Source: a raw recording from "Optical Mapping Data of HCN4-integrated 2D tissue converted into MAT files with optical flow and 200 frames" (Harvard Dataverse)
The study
The deposit holds 25 high-speed optical mapping recordings of cultured 2D cardiac tissue described as HCN4-integrated (HCN4 is a pacemaker channel), with computed optical flow, not shown here. The README lists neonatal rat ventricular cardiomyocytes and calcium imaging; both are inferred to apply.

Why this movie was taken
One of the series, not chosen for its content; it may be uneventful. File-name code 3 is undocumented, perhaps dish or camera position; movies sharing it are probably repeats of one tissue. Single panel. Grey is the authors' normalised signal, brighter meaning higher calcium (inferred), on a fixed scale of -0.4 (black) to 1.0 (white). It shows change over time, not anatomy or cells; dark grey may be resting tissue or no tissue. A 3 x 3 pixel spatial filter is listed, and baseline was apparently removed by a temporal high-pass filter, so dips below baseline after a bright phase and slow recovery can be artefacts. The 300 frames are each the mean of two, from stored frames 201-800 of 4000; 164 x 164 px enlarged 2x. Frame rate, pixel size, indicator, HCN4 cell location and any pacing or drug are unknown.

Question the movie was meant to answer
Does the calcium signal change across this tissue during the excerpt, and if so, where and how?

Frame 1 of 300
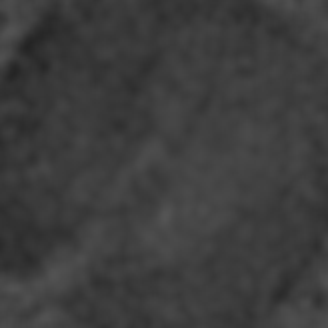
The tissue is a cultured sheet of heart muscle cells, probably neonatal rat ventricular cardiomyocytes, some carrying the pacemaker channel HCN4. In cardiomyocytes generally, an action potential opens L-type calcium channels, and the entering calcium triggers a larger release from the sarcoplasmic reticulum through ryanodine receptors. Cytosolic calcium jumps, the myofilaments contract, and SERCA and the sodium-calcium exchanger then clear the calcium more slowly. Gap junctions pass current to neighbours, so one beat crosses a sheet as a wave. HCN4 opens on hyperpolarisation and carries an inward current that can push a resting cell toward threshold, so HCN4-bearing cells could start beats, though their location here is unknown. The recording tests whether, where and in what order calcium rises.

At this moment most of the sheet is in diastole, probably just after an earlier beat: no wavefront is present, and the left side lies slightly below baseline while a faint diagonal band and a weak spot beside it, just below the centre, lie above it. These are probably the last of a decaying calcium rise; uneven dye loading should not show, because the signal records change over time. The corners do not share the dip, so they may lack active tissue. Because the baseline was filtered out, this level cannot give resting calcium.

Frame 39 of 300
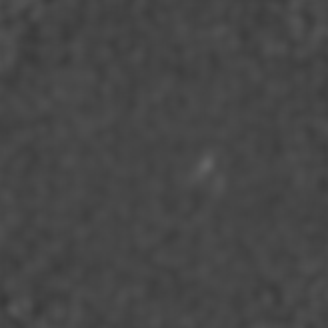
Most of the sheet is still in diastole, and its calcium signal is becoming more even. The left side, slightly below baseline at first, rises to match the rest by about frame 25, and the faint diagonal band beside it fades, as expected after an earlier beat. Some of that recovery may be the baseline filter settling rather than calcium changing.

Against this quiet background, a small group of active cells is creeping through the centre. A faint calcium spot lies just below the centre by about frame 5, fades briefly near 13 to 14, reappears a short step up and to the right by 16 to 18, and then drifts on. By 34 to 36 it is two spots, one above the other, and by 39 one of them is brighter, with a weaker patch beside it. The whole drift covers only about a fifth of the field in 35 frames. Noise or a fixed local release would not move steadily in one direction, so this is probably excitation passing very slowly through a few poorly coupled cells, or a slow calcium wave. It may be left over from the earlier beat or come from a focus, whether HCN4-driven or not. No broad wavefront has formed; outward spread from here would support a focal beat.

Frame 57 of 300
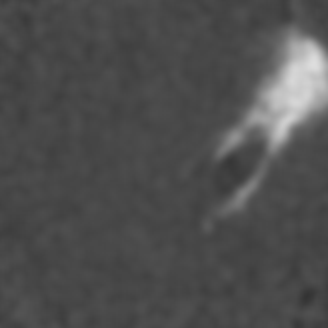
The sheet now shows a propagating calcium wave: weak activity creeps along narrow diagonal paths, then breaks out into a broad region. From frame 39 to 51 the small patch shifts toward the upper right rather than spreading evenly, splits into streaks and dims, as if conduction were close to failing. At frames 53 to 55 a thin strand lengthens outward to the upper-right margin, so the wave reaches that border from inside the sheet rather than entering there. By frame 57 a large group of cells is strongly bright, with two arms trailing back around a darker gap. The lower arm is already faint at 53, before the breakout, so it is probably a side branch of the slow path.

This fits a source-sink mismatch: a few active cells supply too little gap-junction current to excite many resting neighbours until the front finds better coupled or more recovered tissue. The diagonal course may follow cell alignment. The gap was active earlier, so its dip may reflect filtering. My focal-beat idea is weakened; the patch was probably a faint travelling wave, and HCN4's role remains untested.

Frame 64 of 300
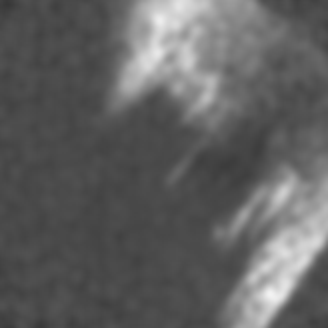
The beat now spreads as two calcium fronts travelling in opposite directions from the breakout near the upper-right margin. One sweeps along the top toward the left; the other runs down the right side to the lower margin. Between them, the cells that fired first fade toward baseline, consistent with SERCA and sodium-calcium exchange clearing calcium, though the filter may exaggerate the fall. Both fronts follow fixed, sharp boundaries with dark corners beyond, probably the tissue edge or inexcitable areas.

The interior lags: thin strands creep toward the lower left while most central and left-hand cells stay quiet, whether not yet reached, refractory or poorly coupled. The strands' shared diagonal supports guided conduction along aligned cells.

Slow passage through the centre, then breakout and two-way spread, is the layout of figure-of-eight re-entry. That remains a guess: the fronts would need to curve around, meet and re-enter the central path. A single beat spreading outward would look the same so far.

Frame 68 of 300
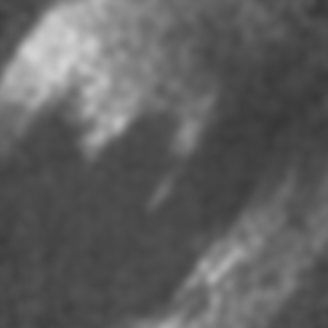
The two calcium fronts are wrapping around a still-quiet interior, and conduction is much faster at the periphery than through the middle. On the left, the broad tongue keeps creeping toward the lower left. Beyond it, cells along the upper-left border begin to brighten at frame 66, are strongly active by 68, and pass a weaker front down the left margin. The other front takes in the nearby strands and starts turning along the lower margin, while the central strand advances only slightly. Behind both, calcium is falling toward baseline.

Alignment alone, my earlier suggestion, does not explain this: the strands lie along the diagonal yet are slow. Interior cells are probably less recovered or more weakly coupled, so each small active group struggles to excite its neighbours. The upper-left corner stays dark beyond a sharp limit, another probable tissue edge.

Both fronts now bend toward the lower left, as figure-of-eight re-entry would require, but neither collision nor return through the centre has occurred.

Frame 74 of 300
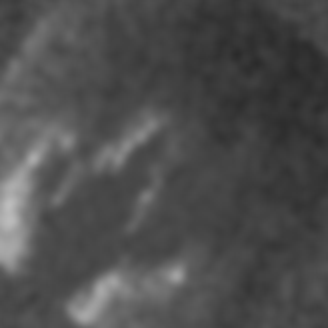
The beat is closing in on the remaining quiet interior, and the two peripheral fronts are nearing each other at the lower left without having met. The left front runs quickly down the margin, while the front along the lower margin slows as it turns left. Upper-left cells peak at frame 69 and are almost back to baseline by 74, probably through SERCA and sodium-calcium exchange.

The broad interior tongue has thinned into separate diagonal strands. An active band's width is roughly conduction speed multiplied by transient duration, so slow conduction with prompt calcium clearance would leave only a narrow strip active. The breaks and low brightness suggest patchy coupling or incomplete recovery; the central strand advances only a little, but has not failed.

The earliest-activated tissue dips below baseline, probably partly from filtering, whereas the upper-right corner does not, supporting a tissue edge there. Re-entry remains unproven: the fronts could instead meet and extinguish each other.

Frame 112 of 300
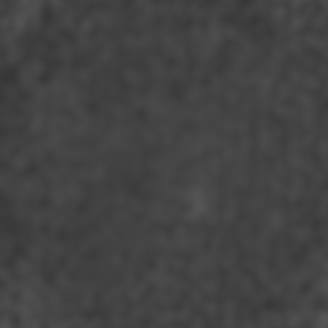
The beat has ended across most of the sheet: by frame 80 its peripheral fronts have closed in on the lower-left interior, leaving closely spaced diagonal strands of active cells. By 87 only a faint diagonal band remains, and it is gone by 93. Most of the wave probably died by collision, because the tissue ahead of each front had just been activated and was refractory. The left side then dips below baseline and largely recovers by 112, partly a filter effect. The fading band and low left side resemble the opening frames, so an earlier beat probably followed a similar route.

Activity has not stopped entirely. At 80 to 82 a weak arc separates from the inner side of the closing fronts and moves toward the centre, leaving a faint streak just below the centre at 85 to 89. A weak spot persists beside it through the 90s, nearly vanishes at 101, and reappears a short step up and to the right by 103, then shifts right of centre by 112, as before the first breakout. This supports slow re-entry through a narrow central path. The brief fade still leaves room for a recurring local focus, HCN4-driven or not.

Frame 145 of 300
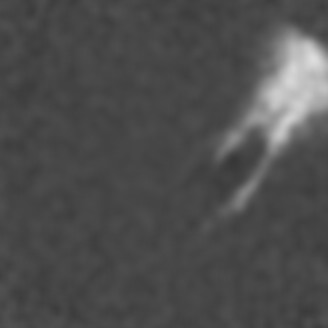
The sheet is starting a second beat that repeats the first in place, order and shape, so this is an organised recurring rhythm. The weak central trail continues through 117, though barely above noise to the eye. By 123 to 129 a faint calcium patch lies right of centre, grows into diagonal streaks by 134, dims at 139, then breaks out near the upper-right margin by 145, about 88 frames after the previous breakout.

The same near-failure and exit argue for a fixed structural feature, probably a narrow, poorly coupled path opening into better-coupled tissue, where gap-junction current finally suffices to excite many cells. Chance differences in recovery, which I also offered earlier, now seem less likely.

Two arms lie on either side of the just-active gap, which is probably refractory. The lower arm is already faint at 139 to 141, before the breakout, so it again begins as sideways spread from the slow path rather than as the wave turning back. Steady repetition and a continuing trail suit figure-of-eight re-entry, but a regular focus at the start of the same path, HCN4-driven or not, would repeat too.

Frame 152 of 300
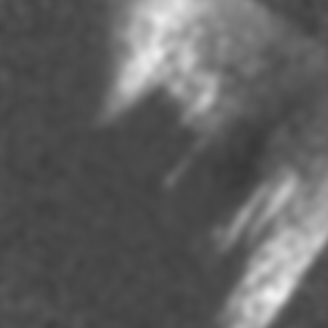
The second beat has split into the same two calcium fronts as the first, one along the top toward the left and one down the right side to the lower margin, seven frames after breakout, as before. That match extends the repeat from breakout to the route, supporting lasting differences in coupling or alignment rather than chance recovery.

The outer fronts are much the faster: the right-hand one reaches the lower margin by about frame 151, while the strands beside the gap creep toward the lower left and almost stall from 150 to 152. A second strand starts as a bright cluster near the outer front at 149 and lengthens toward the lower left alongside the lower one by 152, so it is probably excited from its upper end and conducts along aligned cells. The strands probably supply too little gap-junction current to excite resting neighbours, so the outer fronts, not these arms, carry most of the beat.

Cells at the breakout fade nearly to baseline as calcium is cleared. The gap stays dark; neither front has re-entered it, so re-entry remains undecided.

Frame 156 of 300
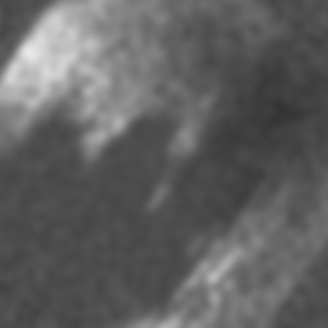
The second beat now rounds the quiet interior on both sides, at the stage the first had reached at frame 68, so the 88-frame interval holds along the route as well as at breakout. Upper-left cells are still quiet at 153, begin to brighten at 154 and are strongly active along the border by 156. Calcium rises almost together across that wide area, meaning the front crosses it in less time than each cell takes to reach its peak: fast, well-coupled conduction.

The neighbouring tongue, by contrast, creeps only slightly at its tip and dims, while its diagonal flank stays sharp and hardly shifts. Activation therefore passes poorly sideways between strands, probably through sparse gap junctions there. The central strand is now two short active segments joined by a faint thread, both creeping toward the lower left as calcium falls behind them.

Near the lower margin, the paired strands merge with the outer front, which turns left, supporting sideways activation there. The just-active gap remains dark, so re-entry is still unproven.

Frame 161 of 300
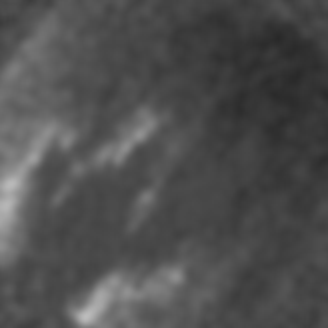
The second beat is closing on the lower-left interior, on the first beat's schedule: upper-left cells peak at frame 157, 88 frames after their previous peak, and are almost back to baseline by 161 as calcium is cleared. The left front runs down the margin and the other turns left along the lower margin, with quiet cells still between them. Meanwhile the tongue thins into separate strands.

The central strand's two segments now part company. The upper hardly advances and fades, while the lower dims around 158, then brightens and creeps toward the lower left by 160 to 161. This looks like conduction that nearly fails and then resumes, probably because gap-junction current takes time to bring the next cells to threshold. The left front covers several times the distance meanwhile.

The surviving strand keeps slow re-entry possible, but its tip remains inside the closing ring and could still be extinguished by collision.

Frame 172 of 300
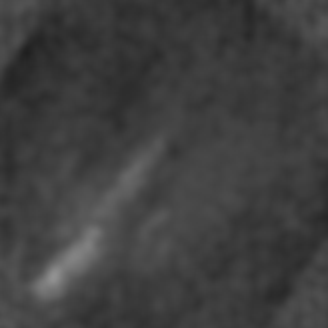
The second beat is ending by collision, which confirms directly what I inferred for the first. The left front sweeps inward and absorbs the tongue by frame 165, while the central strand joins the lower front. Only a narrow diagonal strip of quiet cells remains between them, and it closes from its upper end toward the lower left between 167 and 170. The fronts merge into one band that fades by 172 without passing through, as expected when each meets refractory cells. The lower-left end stays brightest, consistent with firing last.

The closing fronts straighten parallel to the strands, probably because excitation runs more easily along aligned cells than across them. The two-strand pattern at 168 falls 88 frames after its counterpart at 80.

Not all of the wave dies. At 167 the foot of the lower front spreads a weak arm toward the centre; by 169 this is a separate faint arc, and by 171 to 172 a streak just below the centre, while the band behind it fades. The central strand no longer offers a re-entry path, but this escaping arc does: it could be slow conduction into cells that have already recovered, and therefore a possible start of the next cycle.

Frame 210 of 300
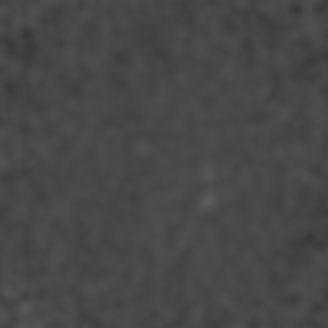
Most of the sheet has returned to diastole, but a small group of active cells appears to be carrying excitation from the end of the second beat toward the next. The collision band is almost gone by frame 178, and the left side, briefly below baseline, evens out by about 204, partly through filter recovery. Meanwhile the weak calcium streak left below the centre at 172 gives way to a spot beside it at 180 to 187. The spot nearly fades at 189, reappears a short step up and to the right at 191, and creeps on through 197 and 204. By 210 two weak spots lie right of centre, close to where activity appeared 88 frames earlier.

This drift argues against a stationary focus and strengthens the case for slow re-entry: a narrow path would delay the impulse until the outer cells recover. The trail is now nearly continuous from one beat's end toward the next, as it was in the previous cycle, with only the one- or two-frame fade near 189. A focus feeding the start of this path is still possible. If the cycle holds, breakout should come near frame 233.

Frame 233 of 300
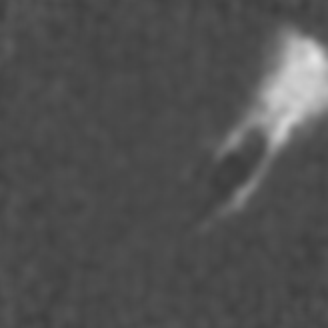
The third beat has broken out near the upper-right margin at the predicted time, giving two successive cycles of about 88 frames with nearly the same shape. Calcium activity runs from the weak spots at frame 210 through paired diagonal streaks at 218 to 225, then a dim, thin strand at 229. It takes about 19 frames to creep roughly a quarter to a third of the field, yet within the next four excites a large group of cells. That jump fits a small source charging its neighbours slowly through sparse gap junctions until it reaches better-coupled tissue.

The lower arm is already faintly visible at 229, as at the same stage of the second beat, so it probably begins as sideways spread from the slow path. The gap between the arms has just been active and is probably refractory. The steady period and continuous trail favour slow re-entry, but a regular focus at the path's start remains possible.

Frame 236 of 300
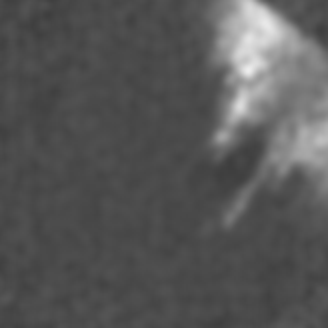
The third beat is dividing into its two outer fronts along the same route as before. Within three frames of breakout, one front reaches the upper margin and turns left, while the other runs about a quarter of the field down the right side. Cells at the breakout have already lost much of their calcium signal, consistent with SERCA and sodium-calcium exchange clearing it, with possible exaggeration by the filter.

The inner side conducts poorly. The upper arm's tip hardly moves while its flank breaks into separate bright clusters. Neighbouring cell groups are therefore firing out of step, probably because gap junctions link them unevenly. The lower strand creeps only slightly toward the lower left, dimming as it goes, and a faint offshoot at its tip detaches and fades by 236. That looks like a small local conduction failure, too few active cells to excite the next.

The gap between the arms stays dark, so this interval does not separate re-entry from a repeating focus.

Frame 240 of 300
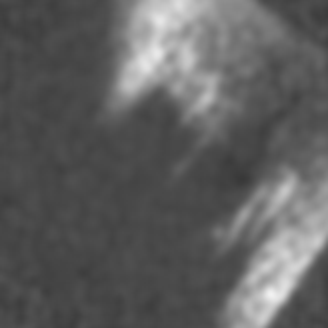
The third beat has both fronts running around the quiet interior on the second beat's schedule, four frames apart from breakout to here as before. The right-hand front follows its sharp limit to the lower margin by about frame 239, roughly half a field in three frames. The top front sweeps left and pushes a tongue toward the lower left.

The inner strands show how fragile slow conduction is. The lower strand dims at 237 to 238, then brightens without gaining much ground. Beside it, a bright cluster appears at 237 near the outer front and lengthens toward the lower left into a second strand by 240. As in the second beat, that strand is probably excited from its upper end and conducts along aligned cells.

The upper arm's tip fades, but a thin, faint strand grows beyond it, apparently the start of the central strand. The dark gap stays unexcited, leaving the beat's origin unsettled.

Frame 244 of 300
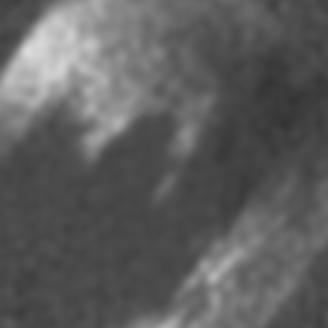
The third beat reaches the upper-left border on schedule: cells there begin to brighten at frame 242 and are strongly active by 244, 88 frames after the second beat. Calcium rises faintly over a wide area before it peaks, so that border is again excited quickly, and its front turns down the left margin.

A notch of quiet cells persists between this border and the neighbouring tongue, whose flank breaks into clusters while its tip slows and dims. The border is therefore probably excited from along the top, not through the tongue's flank, where coupling seems weak. The central strand again has two segments, and both advance as they did at this stage of the second beat, the upper one following the faint leading streak toward the lower left.

On the right, the quiet wedge between the strands and the outer front fills from its upper end downward, so lengthwise and sideways spread may both contribute. That front then turns left along the lower margin as calcium falls behind it. The dark gap stays unexcited, leaving re-entry or focus undecided.

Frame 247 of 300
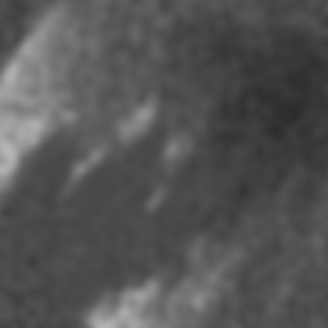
The third beat is closing in from the left and lower margins while the tissue behind it recovers, still on the 88-frame schedule: calcium in the upper-left border peaks at frame 245 and falls sharply by 247 as SERCA and sodium-calcium exchange clear it. Active cells now lie farther down the left margin, and the lower front pushes left along its own margin.

The tongue does not retract as a unit. Its older cells relax, leaving a leading strand that lengthens toward the lower left and a detached patch on its flank. A tiny cluster in the notch also brightens late, at 246, probably cells too weakly coupled to fire with their neighbours.

In the central strand, the upper segment brightens, barely moves, then dims, so its advance at 244 was brief; the lower segment keeps creeping. Slow movement with prompt calcium clearance explains such short segments. Quiet cells still separate the fronts, so no collision has occurred, and the beat's origin remains open.

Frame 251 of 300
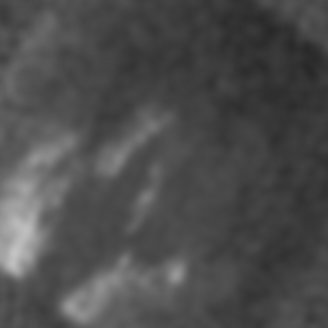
The third beat begins its closing stage: the left front absorbs the tongue's leading strand by frame 251, while the lower front still lies across quiet cells. The left front runs quickly down the margin until 249, then almost stops at its lower end and broadens inward. The lower front's left end also halts with a blunt outline, so both have probably reached a tissue edge across the lower-left corner. Upper-left cells are nearly back to baseline as calcium is cleared.

The interior remains slow and uneven. The tongue's flank patch links briefly with the leading strand, then trails it toward the lower left as a separate band. The central strand's upper segment fades. Its lower one dims at 248 to 249, then brightens and lengthens, again suggesting near-failure followed by recovery. A spur from the lower front now points toward it, while a small cluster behind that front brightens late, probably through weak coupling. The main collision has not occurred, and the beat's origin remains open.

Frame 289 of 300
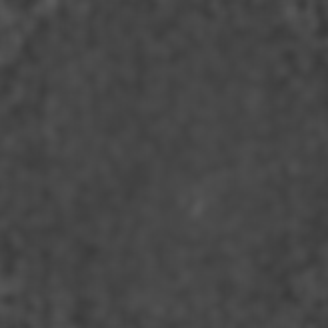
The third beat ends by collision on schedule, while weak activity persists in the centre and starts toward a fourth. By frame 257 the left and lower fronts have squeezed the quiet interior into a thin cleft between two strands, 88 frames after the second beat's closure. The band is almost gone by 264, as expected when the fronts meet refractory cells and SERCA and sodium-calcium exchange clear calcium.

At 260 to 264 a faint streak remains just below the centre, on the band's inner side. It gives way to a spot beside it that is barely above noise but stays in place through 270 and 276, nearly fades at 278, and reappears a short step up and to the right by 280 to 283, shifting slightly further right by 289. The same sequence followed both earlier beats, so slow re-entry through very few cells is strengthened, though a local focus at the start of the path would look much the same.

Meanwhile the sheet dips below baseline and evens out, partly through filtering. All four corners escape the dip, supporting the lower-left tissue edge. The next breakout, due near 321, falls beyond this excerpt.

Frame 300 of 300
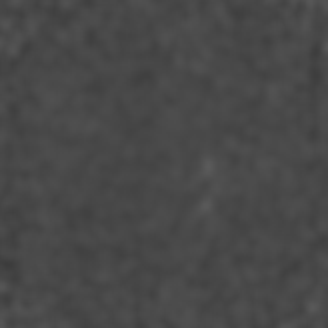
A fourth beat appears to be starting on the same slow path, while the rest of the sheet stays in diastole. The weak calcium patch below and right of centre is faint at frame 291 but still traceable, then shifts slightly up and to the right by 293 to 296. By 298 there are two spots, one just above the other, and they are slightly farther apart by 300. Two weak spots also lay right of centre at frame 210, one 88-frame cycle before 298, so this is probably the recurring early stage rather than noise. The pair could be one small wave dividing around poorly coupled cells, or two-way spread from a local focus.

Across the excerpt, calcium therefore rises in three full beats, each creeping through the centre, breaking out near the upper-right margin, circling the periphery and colliding at the lower left. After each beat a weak trail leads from the inner side of the collision back to the slow path, which favours slow re-entry. A focus at the path's start is not excluded, and HCN4's role is untested.

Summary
In this cultured heart-muscle sheet, action potentials normally trigger calcium release from the sarcoplasmic reticulum, gap-junction current excites neighbouring cells, and SERCA and sodium-calcium exchange clear the calcium. The movie opens in diastole, probably just after an earlier beat. Three full beats then follow nearly the same route every 88 frames. Weak calcium activity creeps through cells right of centre and breaks out near the upper-right margin at about frames 57, 145 and 233. Two fast fronts run around the periphery, reaching the upper-left border near 68, 156 and 244, while strands in the interior advance slowly along a shared diagonal. The fronts close in on the lower-left interior near 80, 168 and 256, and most of the wave then dies, probably because each front meets refractory cells. A weak arc escapes the inner side of the closing fronts toward the centre, and a faint spot drifts from there back to the slow path before each new breakout. Weak spots at 298–300 suggest a fourth beat. Slow re-entry through the centre is the better-supported cause; a regular focus at the start of the path is not excluded, and HCN4's role is untested.

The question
Yes: the calcium signal changes strongly across most of the sheet, and the movie answers where and how clearly. Quiet intervals (frames 1 and 300) contrast with travelling waves. Frame 240 shows the two outer fronts; frames 74 and 162 show them closing on the slow interior in almost the same pattern; 165–172 show them merging. The corners stay inactive, probably beyond the tissue edge. The movie answers only partly how each beat begins: the weak trail can be followed almost throughout each interval, including 117 and 270–276, but it nearly vanishes for a frame or two near 13, 101, 189 and 278 before reappearing a short step farther on. Filtering prevents measurement of resting calcium, and speeds and rate have no physical units.

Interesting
1. Weak activity bridges each interval and precedes abrupt breakout (1–57, 80–145, 168–233). A poorly coupled path may feed better-coupled tissue; source-sink mismatch is expected where a small path expands (PMC4217357). Three other recordings, apparently of the same tissue, differ: the central area shows no detectable trail for at least 25 frames, then fires abruptly and spreads both ways along the diagonal, with shorter intervals (about 70–83 frames), as a focus would. So this area can probably start beats by itself, yet the unbroken rhythm and trail here favour re-entry (moderately sure). Voltage mapping at higher magnification, cutting the path, and entrainment pacing could separate them. HCN4-carrying cells speed beating of rat ventricular layers (PMC6337610), so an HCN blocker such as ivabradine plus mapping of HCN4 cells would test pacemaker involvement.

2. Interior strands creep while peripheral cells fire quickly, although both belong to one beat. Sparse gap junctions or incomplete recovery could explain this; I am confident of the speed difference, not its cause. Pacing from several sites and at slower rates, then staining connexin 43 and sarcomeres, would help.

3. Fine detail recurs: the strands at 74 and 162 nearly match, and the central strand dims and then recovers near 158–161 and 248–251. Fixed structure probably sets these near-failures (moderately sure). Longer recordings and partial gap-junction block should make the same sites fail first.

